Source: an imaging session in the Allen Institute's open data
# A column of visual cortex keeps working after the mouse quits

About twelve minutes into an hour of training, this mouse gave up. She did not doze or slow down. She ran on at about 56 cm/s in front of the same pictures and let 279 chances of a water reward go by. Her primary visual cortex went on flagging changes of picture almost as clearly as before.

The long, steady run that followed gives an unusually clean view of how one column divides its work. A thin sheet of cells answers first, and answers again when a picture disappears. The cells above it favour what is new. The cells just below it are slow, busy and tied to running, and many of them build up a trace of the picture during the blank gaps.

## The circuit and the experiment

In the textbook scheme, signals from the eye pass through the thalamus into layer 4 of the cortex. They move up to layers 2 and 3, and down to layer 5, which sends output to the rest of the brain. Here 4,052 cell bodies were imaged in a column 400 µm wide, at eight depths from 45 to 317 µm. Excitatory and inhibitory neurons alike carried a fast calcium sensor confined to the cell body, jGCaMP8s, and the two kinds cannot be told apart. Activity is given as ΔF/F, the percentage change in a cell's fluorescence. Each depth was sampled 9.5 times a second, but averaging over thousands of flashes resolves much finer timing.

The mouse, a five-month-old female, was at the first stage of change-detection training that uses natural scenes. One of eight pictures flashed for 250 ms, with 500 ms of grey between flashes. It repeated about a dozen times and then changed, and a prompt lick earned water. Five minutes of blank screen came before and after the task.

A faint trace of monitor light in the images confirmed the stimulus timing to within 10 ms and was subtracted. The focus drifted by at most 1.5 µm, and neighbouring depths showed no sign of sharing cells. All measurements below come from this one session.

## A fast sheet that reports both arrival and removal

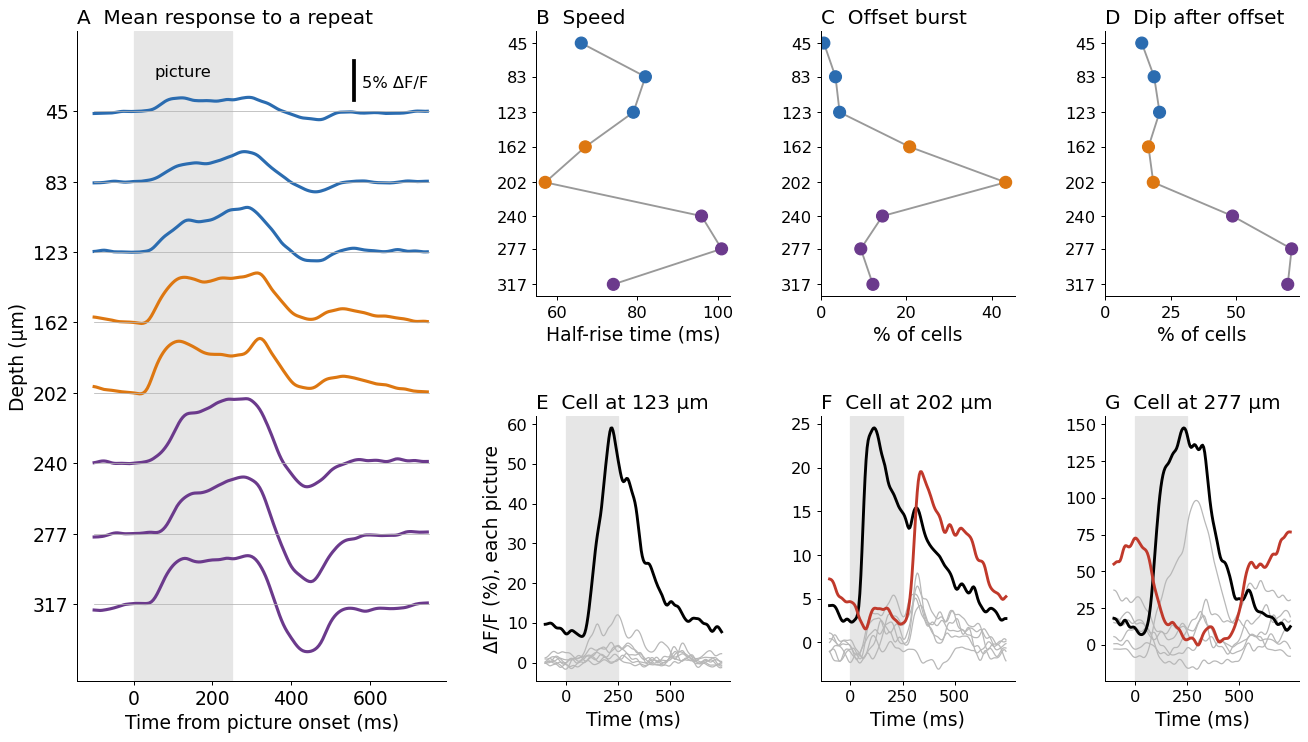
The cells at 202 µm led the column. Their mean response reached half its initial height 57 ms after a picture appeared (panels A and B). Cells at 83–123 µm needed about 80 ms. Cells at 240 µm, only 38 µm below the leaders, needed 96 ms, and those at 277 µm needed 101 ms. The deepest cells were quicker again, at 74 ms, as were the few at the very top. The gap between 202 and 240 µm held among single cells with responses of similar size.

The same sheet fired a second burst about 70 ms after the picture vanished (C). This offset burst appeared in 43% of cells at 202 µm, against 21% at 162 µm, 14% at 240 µm and 4% at 83–123 µm. Only 2% of the sheet's cells passed the same test at a moment when nothing changed on the screen. The stray monitor light dipped during all eight pictures, so each offset was probably also an overall brightening, which may contribute to the burst.

A cell usually greeted one picture and marked the departure of another (F, where each line is one picture). Among 204 cells with both responses, the best picture at onset was the same in two halves of the trials for 77%. It was also the best picture at offset for only 2–23%, depending on the allowance made for lingering calcium. Chance would give one in eight.

Cells driven directly by the thalamus could behave this way. If a cell wants a patch of the scene to brighten, it will fire when a locally bright picture arrives and when a locally dark one leaves. Together with its speed, this makes the sheet the probable thalamic input layer, although 202 µm is much shallower than layer 4 is usually placed. The window may have compressed the tissue, or the surface may have been set too deep. No anatomical marker confirms the layer.

## Sparse cells above, busy cells below

Overall, 78% of cells responded to at least one picture, but their generosity depended on depth. At 83 µm, 54% responded, each to two of the eight pictures on average. At 277 µm, 90% responded, each to four. A single repeated flash raised fluorescence by more than 30% in 4% of cells at 83 µm and 13% at 240 µm. Equal stretches of blank screen gave 2% and 6%.

Large calcium events were rare and brief. The median cell produced 4.6 a minute during the task and 1.6 a minute on the blank screen, counting only events well clear of the noise, which for a typical cell meant above 70% ΔF/F. A typical one peaked near 90% and fell by half within about 0.2 s. The busiest tenth of cells supplied 30% of the task's events. On the blank screen, cells at 240–277 µm produced about three a minute, against one at both 83 and 317 µm.

The deep cells stayed active while a picture lasted and then paused. About 200 ms after it vanished, 70% of cells at 277–317 µm dipped below their between-flash level, compared with 14–21% at 202 µm and above (D). Firing inferred from the calcium signal fell at that moment at every depth, to about a quarter of its between-flash level outside the fast middle depths. So the pause is probably column-wide, and shows best where there is background activity to interrupt. One guess is that the sheet's offset burst recruits inhibition that causes it, although pictures with larger bursts did not reliably give deeper dips.

Electrode recordings find that layer 5 cells fire fastest and superficial cells slowest (Senzai and colleagues, 2019, Neuron). That fits the deep cells being in or near layer 5, but only loosely. The busy cells at 240 µm were as small as those of the sheet, covering 84 µm². The large cell bodies typical of layer 5 came deeper, reaching 119 µm² at 317 µm. The busy band may therefore straddle the border of layers 4 and 5.

## The preference for a new picture grows toward the surface

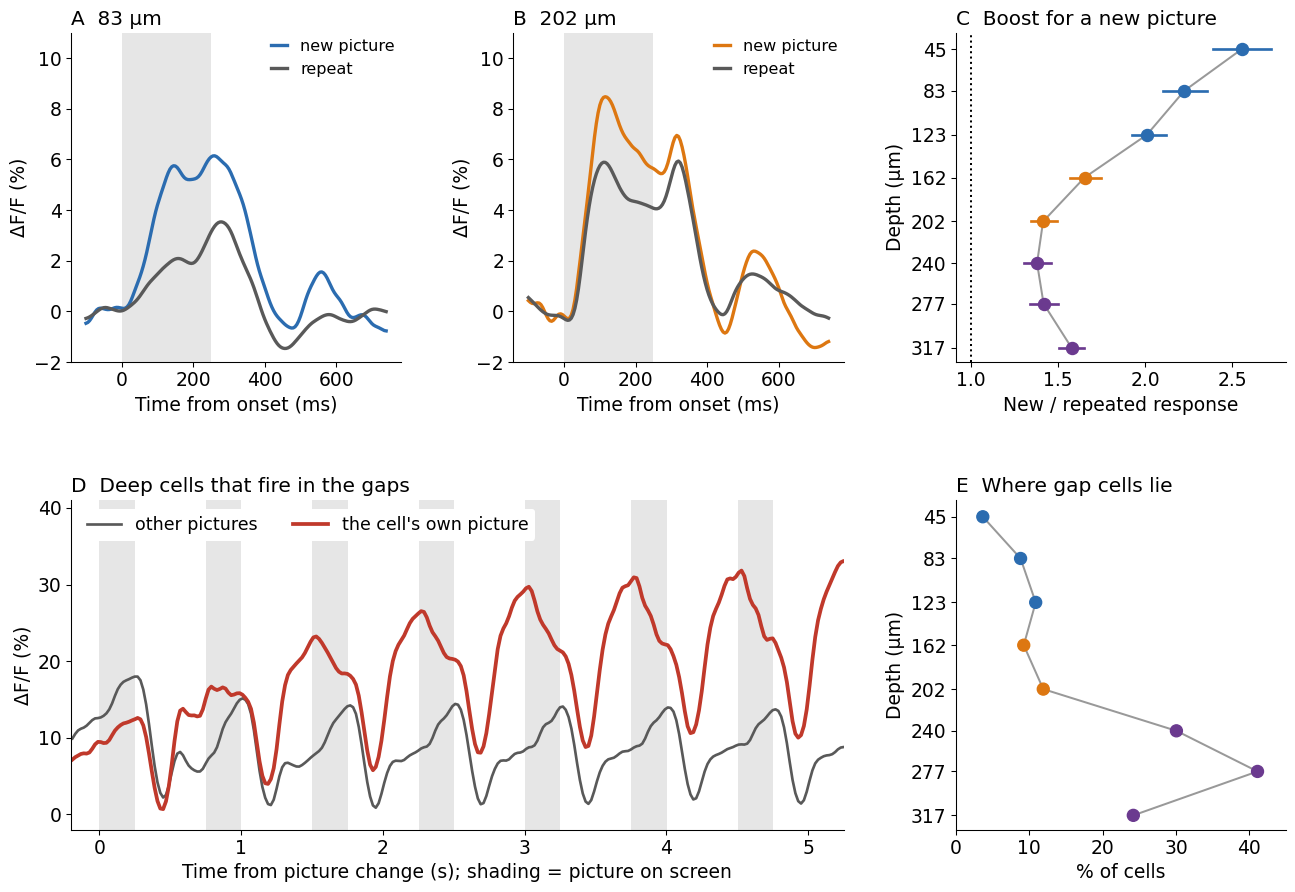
Cells at every depth answered a changed picture more strongly than its sixth to tenth showing, but the boost climbed in orderly steps (A to C). It was 1.4-fold in the fast sheet, 1.7-fold at 162 µm, 2.0-fold at 123 µm, 2.2-fold at 83 µm and 2.6-fold among the few cells at 45 µm. Below the sheet it stayed between 1.4 and 1.6. The extra response itself was about 2–3% ΔF/F at every depth, so the ratio climbed largely because upper cells answered repeats so weakly. These values come from after the mouse had quit, while she was running, so reward and licking cannot explain them. Most of the extra firing was gone by the second showing.

A likely mechanism is adaptation that compounds at each synapse on the way up. A model with depressing synapses captures both the neural adaptation and part of the pattern of mouse errors in this task (Hu and colleagues, 2021, PLoS Computational Biology). Recordings with oddball stimuli place simple adaptation in layer 4 and an added response to the unexpected in layers 2 and 3 (Gallimore and colleagues, 2023, preprint). This session cannot separate the two, and a higher firing threshold near the surface could also steepen the ratio. The gain in usable information was modest. On a scale where 0.5 is chance and 1 is perfect, 400 upper cells told changes from repeats with a score of 0.89, and 400 cells of the sheet with 0.83.

## Deep cells carry a trace of the picture through the gaps

Many cells did the opposite of adapting. Each fired in the grey gaps between flashes of one particular picture, ending those gaps at least 10% ΔF/F above its level for the others (D above, and the red trace in panel G of the first figure). There were 490 such cells at 240–317 µm, 32% of that population, against 10% higher up. They were commonest at 277 µm, where they made up 41% (E).

Their gap activity grew with repetition. On trials not used to pick such cells, it exceeded their activity between other pictures by 7% ΔF/F after the first flash, 18% after the third and 24% after the seventh. When the picture changed, the excess fell to about two-fifths within one flash and to a sixth within two. Leftover calcium alone cannot produce this signal, because it rises during the gap from a trough. It also remained when no correction was made for the glow of surrounding tissue.

One reading is an afterimage. If the retina or thalamus adapts to a picture over several seconds, a uniform grey screen comes to look like that picture with light and dark reversed. It should then excite cells that the picture itself suppressed, and some cells did behave like this. But the population leaned only slightly that way. On its first showing, a cell's gap picture was one of the two that drove it least in 33% of cells, and one of the two that drove it most in 18%, where chance is 25%.

Anticipation of the next flash is the other candidate, and no flashes were omitted to test it. The build-up occurred while the mouse ignored the task, and after the very last flash of the hour the excess took about three seconds to fade. Both favour a passive origin. Either way, the column keeps an active, picture-specific trace through the interval the animal has to remember across.

## The mouse stops answering while the change signal continues

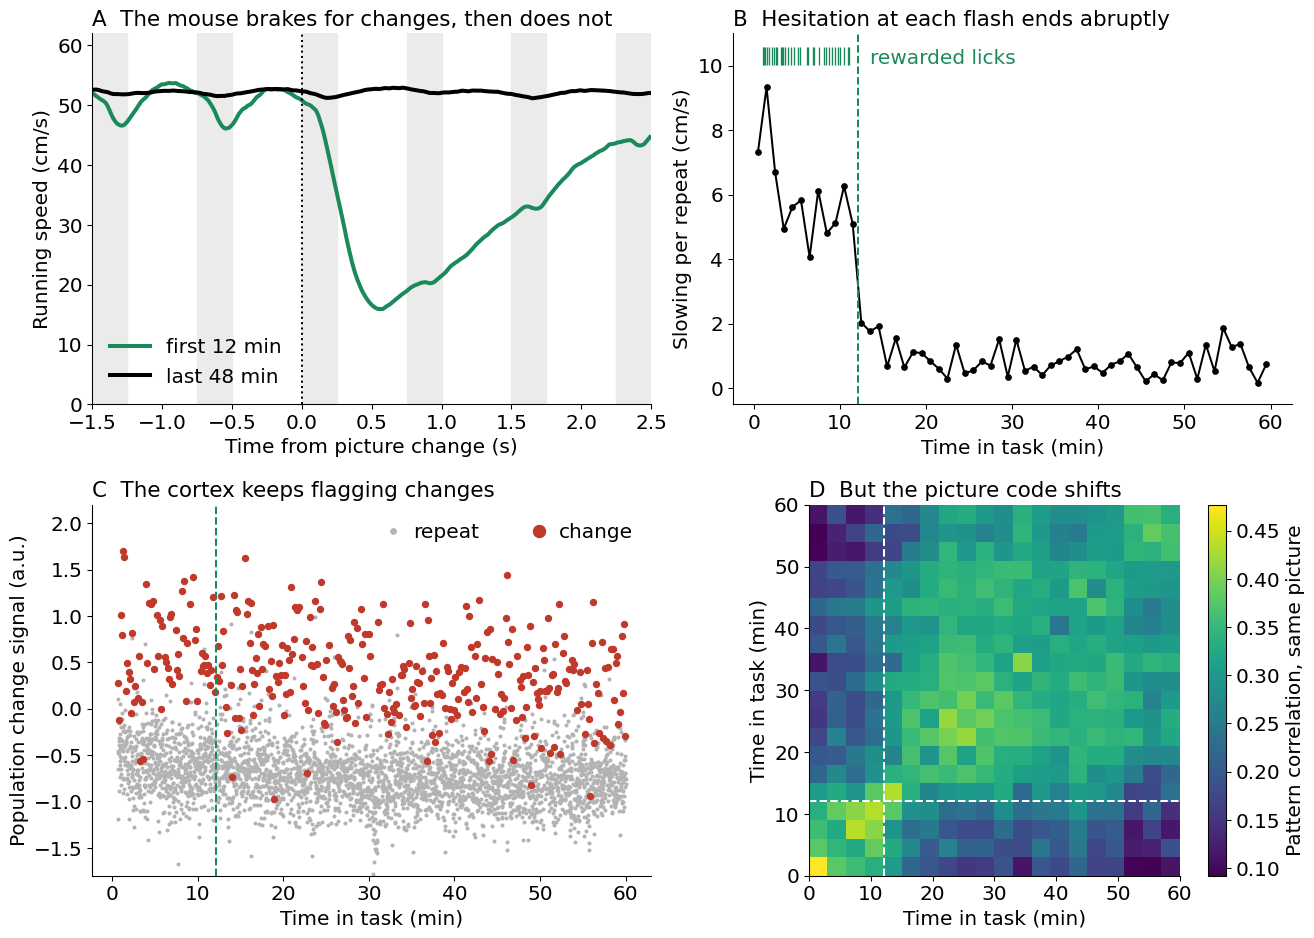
For 11 minutes the mouse worked, licking in time for 33 of 56 changes with a median delay of 0.60 s. Her legs answered well before her tongue (A). Her speed on changes parted from her speed on repeats after about 150 ms. She braked hard, losing more than 40% of her speed, on 75% of changes and 7% of repeats. Even an ordinary repeat made her hesitate by 5.9 cm/s.

She quit in two steps. After her last reward she braked for five more changes in a row without licking. Then the braking ended too, and for the remaining 48 minutes it followed 7% of changes and 6% of repeats. The hesitation at each flash collapsed within about a minute and settled at 0.8 cm/s (B). She ran for 93% of the time both before and after.

The column's change signal showed no such break (C). Activity in roughly the first 200 ms of a flash separated changes from repeats with a score of 0.98 while she worked, 0.97 after she quit and 0.96 in the last ten minutes. The mean response to repeats did shrink over the hour, from 7.1% to 3.8% ΔF/F. But it had already fallen to 5.1% in the five minutes before she quit, and was 4.8% in the five minutes after. What changed probably lay downstream, in her motivation or in the link from vision to action. She had received 0.26 ml of water, and the session does not show why she stopped.

While she worked, the column's earliest response was larger before the 46 changes she braked for than before the 14 she ran through, 7.4% against 4.9%. This is weak evidence for a decision signal. The difference was no longer reliable once the pictures, her speed and the time in the session were allowed for (p = 0.11). One picture evoked an early response of only 1.2%, against 4.3–6.9% for the others, and she braked for none of its five appearances. That picture may simply have been hard to see. Among the other seven, stronger responses did not bring more braking.

## The cells that carry each picture do change

The column did not stay entirely the same. The pattern of cells activated by each picture shifted at about the time she quit (D, which shows raw correlations). On a scale where 1 means identical apart from trial noise, the ten minutes before and after quitting had a similarity of 0.75. The next pair of ten-minute stretches had 0.96. By the end of the hour, similarity to the working period was down to about 0.5. The shift around quitting was greatest at 240 µm (0.61) and least at 317 µm (0.89).

The shift was spread over roughly minutes 10 to 16. Another about as sharp came near minute five, while she was still working, so quitting need not be the cause. All these comparisons use flashes during running and away from licks. Enough of the code survived that a readout built on the working period named 99% of later pictures correctly.

Attention could have reweighted the cells, but a shift of gaze or pupil size is at least as plausible. A small turn of the eye slides every picture across the receptive fields and recruits different cells. In 6 of 229 later runs of a picture, the early pattern briefly returned, which suits a wandering eye better than lasting plasticity. Eye measurements were not available to decide.

## A narrow band of deep cells follows running

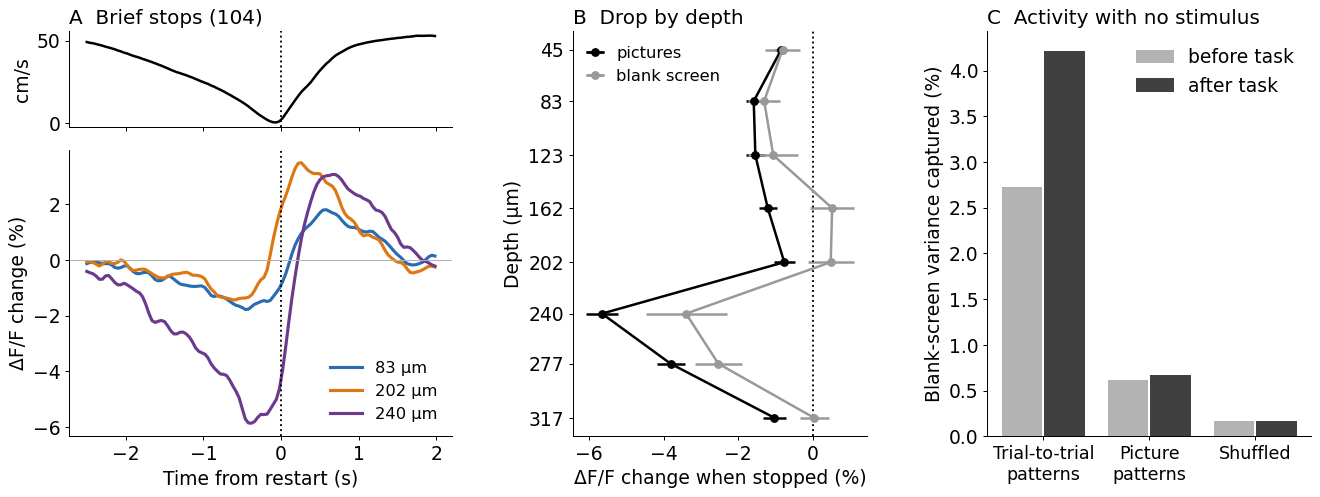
After quitting, the mouse broke her run with 104 brief stops that involved no licking. The slow, busy band beneath the fast sheet felt these most (A and B). Activity fell by 5.6% ΔF/F at 240 µm and 3.8% at 277 µm, but by only 1.5% at 83–123 µm, 0.8% at 202 µm and 1.0% at 317 µm. At 240 µm, half the cells dropped reliably and 3% rose. Fourteen stops on the blank screen gave a similar but shallower profile, so the effect does not need pictures. Movement of the brain is unlikely to single out two depths and spare their neighbours.

The column gave little warning of a stop. Until the wheel was already slowing, its activity predicted one with a score of only about 0.6. When she set off again, activity overshot by 1–4% at all depths. The fast sheet rose ahead of the cells above and below it, as it might if her eyes moved at that moment.

Running is known to raise activity in mouse visual cortex. The surprise here is the sharp border, at the same depth where response speed changes. Cells at 240–277 µm may receive a steady drive linked to movement or arousal, which would also help to explain their high background activity.

## On a blank screen, cells keep their partners but show no replay of the pictures

With nothing to see and the mouse still running, cells were almost independent. The mean correlation between pairs was 0.009. The weak structure that remained resembled the one that made responses vary from trial to trial. Pairs that fluctuated together on the blank screen also tended to do so during the task, with a correlation of 0.39 across pairs, or 0.37 with running speed removed. Sharing a taste in pictures said little about it (0.05).

The seven main patterns of trial-to-trial variation captured 2.7% of blank-screen variance before the task and 4.2% after (C). The seven patterns that distinguish the pictures captured 0.62% and 0.67%. That is above the 0.17% found with the cells' timing shuffled, but it grew less over an hour of viewing than the trial-to-trial share did. No blank-screen moment matched a picture's pattern with a correlation above 0.18, whereas a typical real flash reached 0.44. Ongoing activity probably reflects shared inputs and local wiring that operate whether or not a picture is present. Replay during quiet rest remains untested, because this mouse hardly rested.

